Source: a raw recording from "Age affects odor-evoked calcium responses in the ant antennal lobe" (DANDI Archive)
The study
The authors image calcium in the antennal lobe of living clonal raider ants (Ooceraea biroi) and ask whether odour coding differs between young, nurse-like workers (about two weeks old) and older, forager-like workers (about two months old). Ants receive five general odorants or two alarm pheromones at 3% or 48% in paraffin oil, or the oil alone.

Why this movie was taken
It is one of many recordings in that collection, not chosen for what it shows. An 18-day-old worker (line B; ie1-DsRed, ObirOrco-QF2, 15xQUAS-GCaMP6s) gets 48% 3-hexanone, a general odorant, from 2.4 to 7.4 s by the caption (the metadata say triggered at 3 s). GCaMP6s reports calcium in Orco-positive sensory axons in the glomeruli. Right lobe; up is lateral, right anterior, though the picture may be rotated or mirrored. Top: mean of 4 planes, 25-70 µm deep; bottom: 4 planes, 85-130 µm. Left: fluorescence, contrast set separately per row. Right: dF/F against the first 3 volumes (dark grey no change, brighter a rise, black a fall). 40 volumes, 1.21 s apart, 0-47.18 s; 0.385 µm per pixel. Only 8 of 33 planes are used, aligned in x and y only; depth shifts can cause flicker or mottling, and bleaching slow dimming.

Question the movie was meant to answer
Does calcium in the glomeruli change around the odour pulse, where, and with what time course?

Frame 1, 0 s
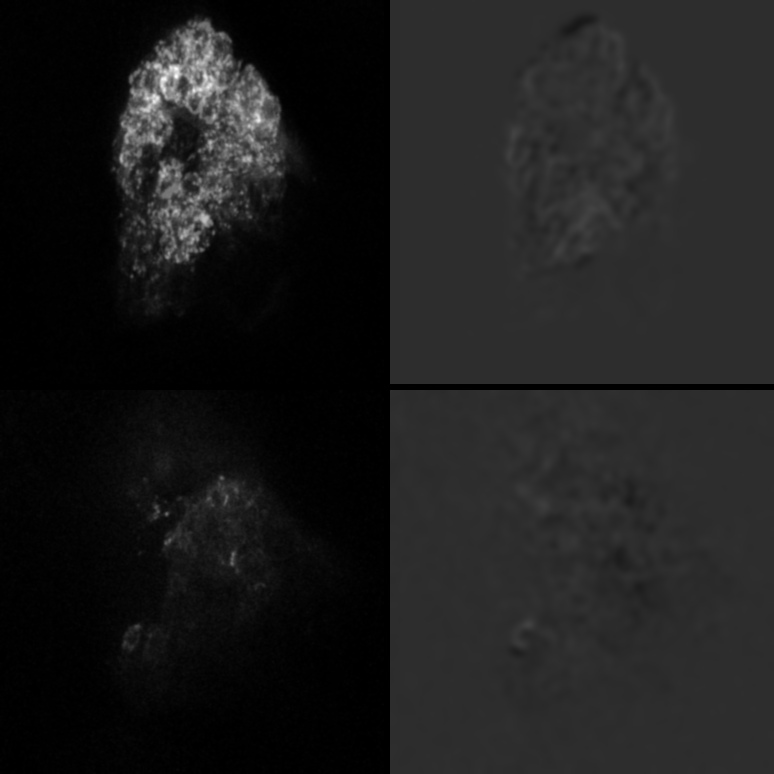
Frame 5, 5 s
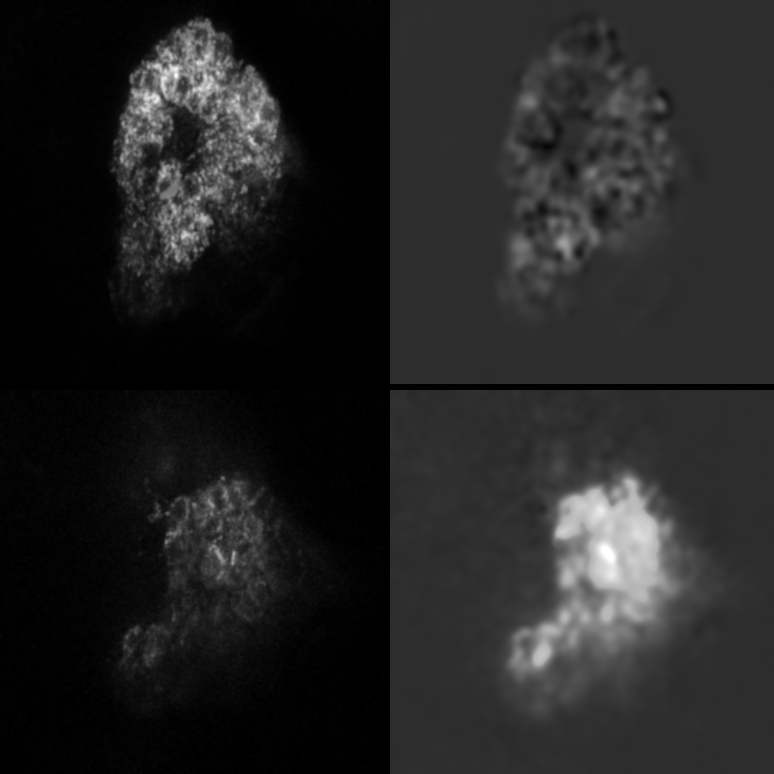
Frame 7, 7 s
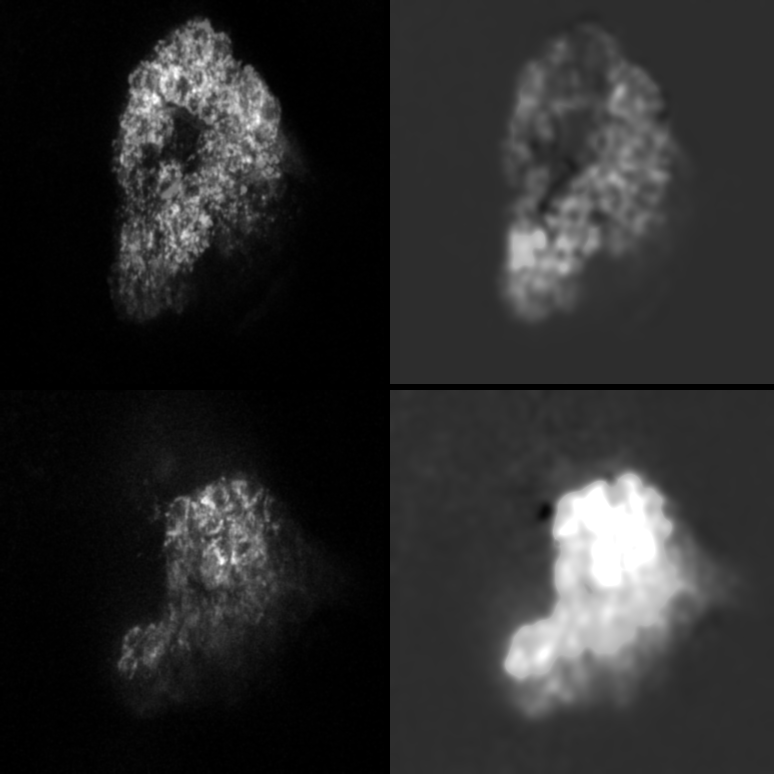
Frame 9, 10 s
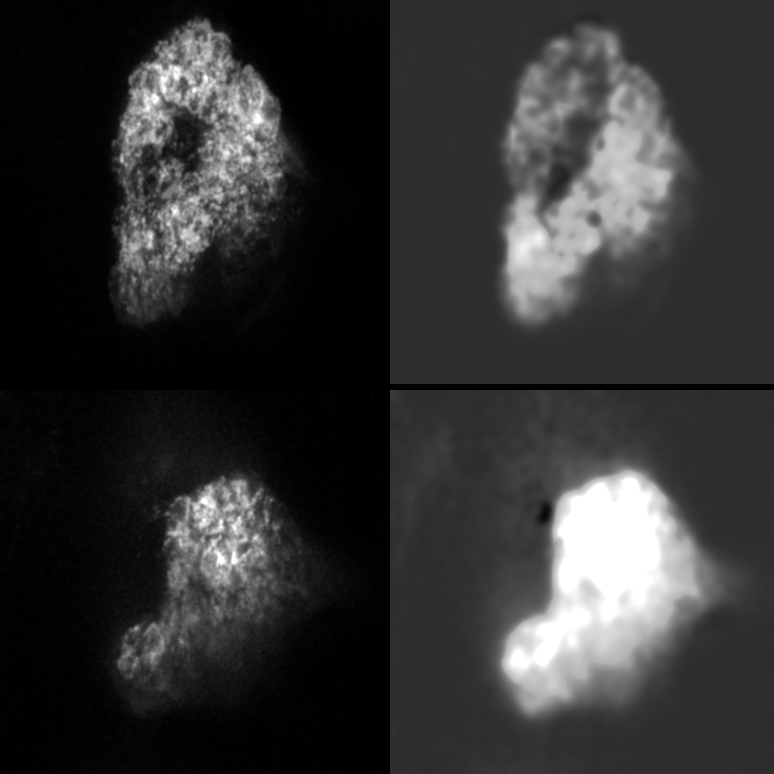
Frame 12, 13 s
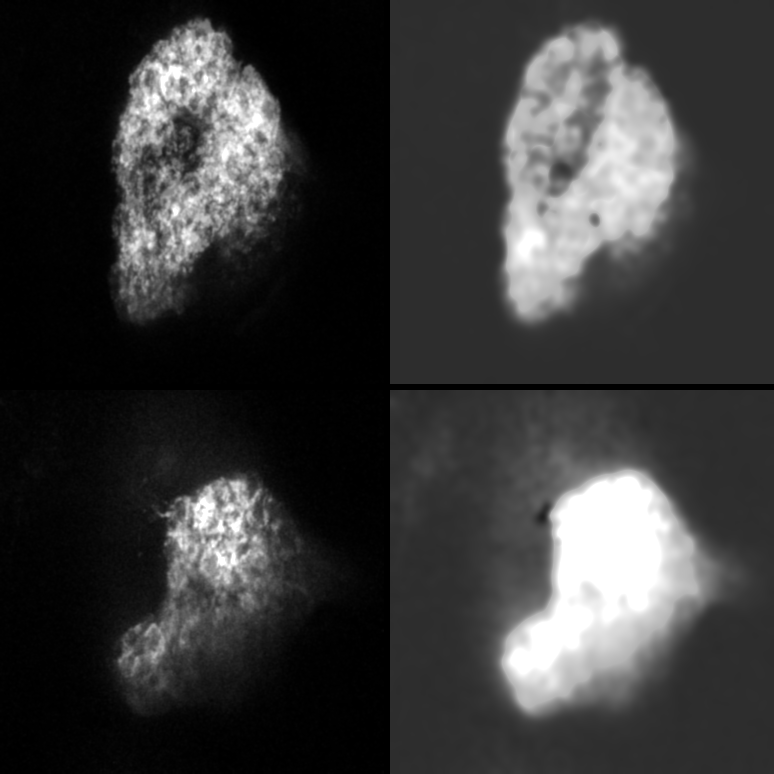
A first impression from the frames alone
Deep input goes from a few glomerulus-sized patches to nearly lobe-wide within one volume. Seen: at 3.6 s only a few compact patches are raised; at 4.8 s almost all deep labelled neuropil is raised. Established: axons sharing a receptor converge on a glomerulus, and published imaging from this group describes sparse odour responses in this species, so near-global recruitment is not the expected pattern. Inference: the best-tuned receptors may cross threshold first and 48% odour may then recruit weakly tuned ones. Coupling between terminals, ramping odour concentration, or scattered light from a few very bright glomeruli could also widen the apparent response. A very dim resting signal inflates deep dF/F.

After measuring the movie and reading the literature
Strong 3-hexanone lights most of the deep lobe
In a young ant given very strong 3-hexanone, calcium rises across most of the deep part of the brain's smell centre; the apparent jump from a few spots to almost everywhere is largely one broad pattern climbing out of the noise, with a few spots truly ahead, and the authors already reported such broad responses.

Not tested, because the files do not exist here: oil alone, weak 3-hexanone, single depth-aligned planes and faster imaging. The cause of the spread is therefore inferred.

Odour-bearing air reaches the ant about 3 s in, so frames 4 and 5 catch the start of the response in sensory axon terminals. The first reader saw a few patches become a lobe-wide rise in one volume, and the display shows that. In linearised fluorescence 40% of deep tiles exceed noise at frame 4 and 97% at frame 5. That mask is drawn from the response; with one drawn from resting fluorescence the figures are 32% and 82%, reaching 99% by frame 12. 'Most' is safe, 'nearly all' comes later.

The rise is odour-specific as far as counted: 4 of 4 movies of 48% 3-hexanone, from three young ants, and 0 of 2 movies of ethanol or propionic acid.

Much of the jump is a threshold effect. Shrinking the frame-5 pattern to frame 4's mean and adding noise predicts 39% of tiles, against 40% seen; in this ant's other trial 50% against 47%. In a second ant the test failed (25% predicted, 36% seen) and in a third it was borderline (5%, 11%); both onsets were wider than predicted, the opposite of a narrow start. Against the simple account, the main movie does widen a little more than scaling allows (participation ratio 0.49, predicted 0.64), four of 91 tiles lead, and times to 20% of peak span 1.5 s. Mean growth is steady only after frame 4. A modest order of onset is therefore likely.

Could processing have made it? Lateral spill from the early patches predicts about 20 units where 118-144 were measured. But each image is a mean of four planes 15 µm apart, so overlapping glomeruli and axial blur must add apparent breadth, by an unknown amount; 1.21 s sampling also turns any ramp into a step. 'Nearly every glomerulus' is not shown.

The early anterolateral ring repeats in 2 of 2 trials of one ant, and the order repeats marginally better than shifted controls (0.44, maximum 0.42). The other two ants showed no matched patches. Best-tuned receptors leading is possible; coupling between sensory neurons, which the authors discuss, is neither needed nor excluded.

The source removes the surprise: concentrated 3-hexanone frequently gave very broad responses in young ants (Figure S3A), and sparseness there concerns alarm pheromones. Onset order is not analysed in its text. Broadening with dose is known in honeybees. The finding is real and largely ordinary.

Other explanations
1) A distinct recruitment step (weakly tuned receptors added, or coupling between terminals or sensory neurons): coverage counts do not require it in 2 of 4 movies and onset is too wide, not too narrow, in the other 2; but the main movie does widen from 4 to 5 beyond the scaled pattern, and the largest increment falls there, so it is not excluded. The source paper itself raises gap-junction coupling of sensory neurons. 0.12. 2) Scattered light from a few bright glomeruli: halo e-fold about 17 px (6 µm); spill from frame-4 patches predicts 17-23 units against 118-144 measured outside them at frame 5; texture above 3x noise in 74% of tiles at frame 5, so 26% do not show it yet, and 98% at frame 12. The kernel is a lateral edge fit, and axial blur is unmeasured. 0.08 as main cause. 3) Ramping concentration at the antenna: fits the slow rise; not recorded. 0.5 as a contributor, compatible with the best explanation. 4) Depth motion or display scaling: 0% deep tiles in the same ant with ethanol, though motion is visible in the shallow row there. 0.02. 5) Dim F0: inflates the numerical dF/F, but raw dF is itself wide.

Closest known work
Nearest, PMC11265976 (opened): same dataset, odorant, dose and age; reports the very broad response; gives no onset sequence in the text. What is left as new is only a possible repeatable set of lead tiles in one ant. PMC3474990 (opened): honeybee antennal lobe, glomeruli active at low concentration stay strongest and more join as concentration rises; a dose series, not time within one pulse. PMC2841603 (opened): Camponotus projection neurons, glomeruli differ in time course, some peaking after odour end; other species and cell type. PMC5684307 (abstract only): earliest-activated receptors as an odour identity code; an idea here, other system. PMC10334690 (Hart 2023): tried, not in the open collection.

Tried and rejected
Response-derived mask as the sole evidence for 'nearly all' (circular; replaced by a resting-fluorescence mask, which lowers 97% to 82% at frame 5). Near-linear growth as evidence about the 4-5 step (rejected: it holds only after frame 4 in the main movie, and increments in the same ant's other trial are uneven: 33, 140, 65, 54, 95). Lateral blur from early patches. Motion and bleaching. Early order as an effect of dim F0 (correlation only -0.24). Not possible with these files: single or depth-aligned planes, sub-volume timing, oil alone, 3% 3-hexanone.

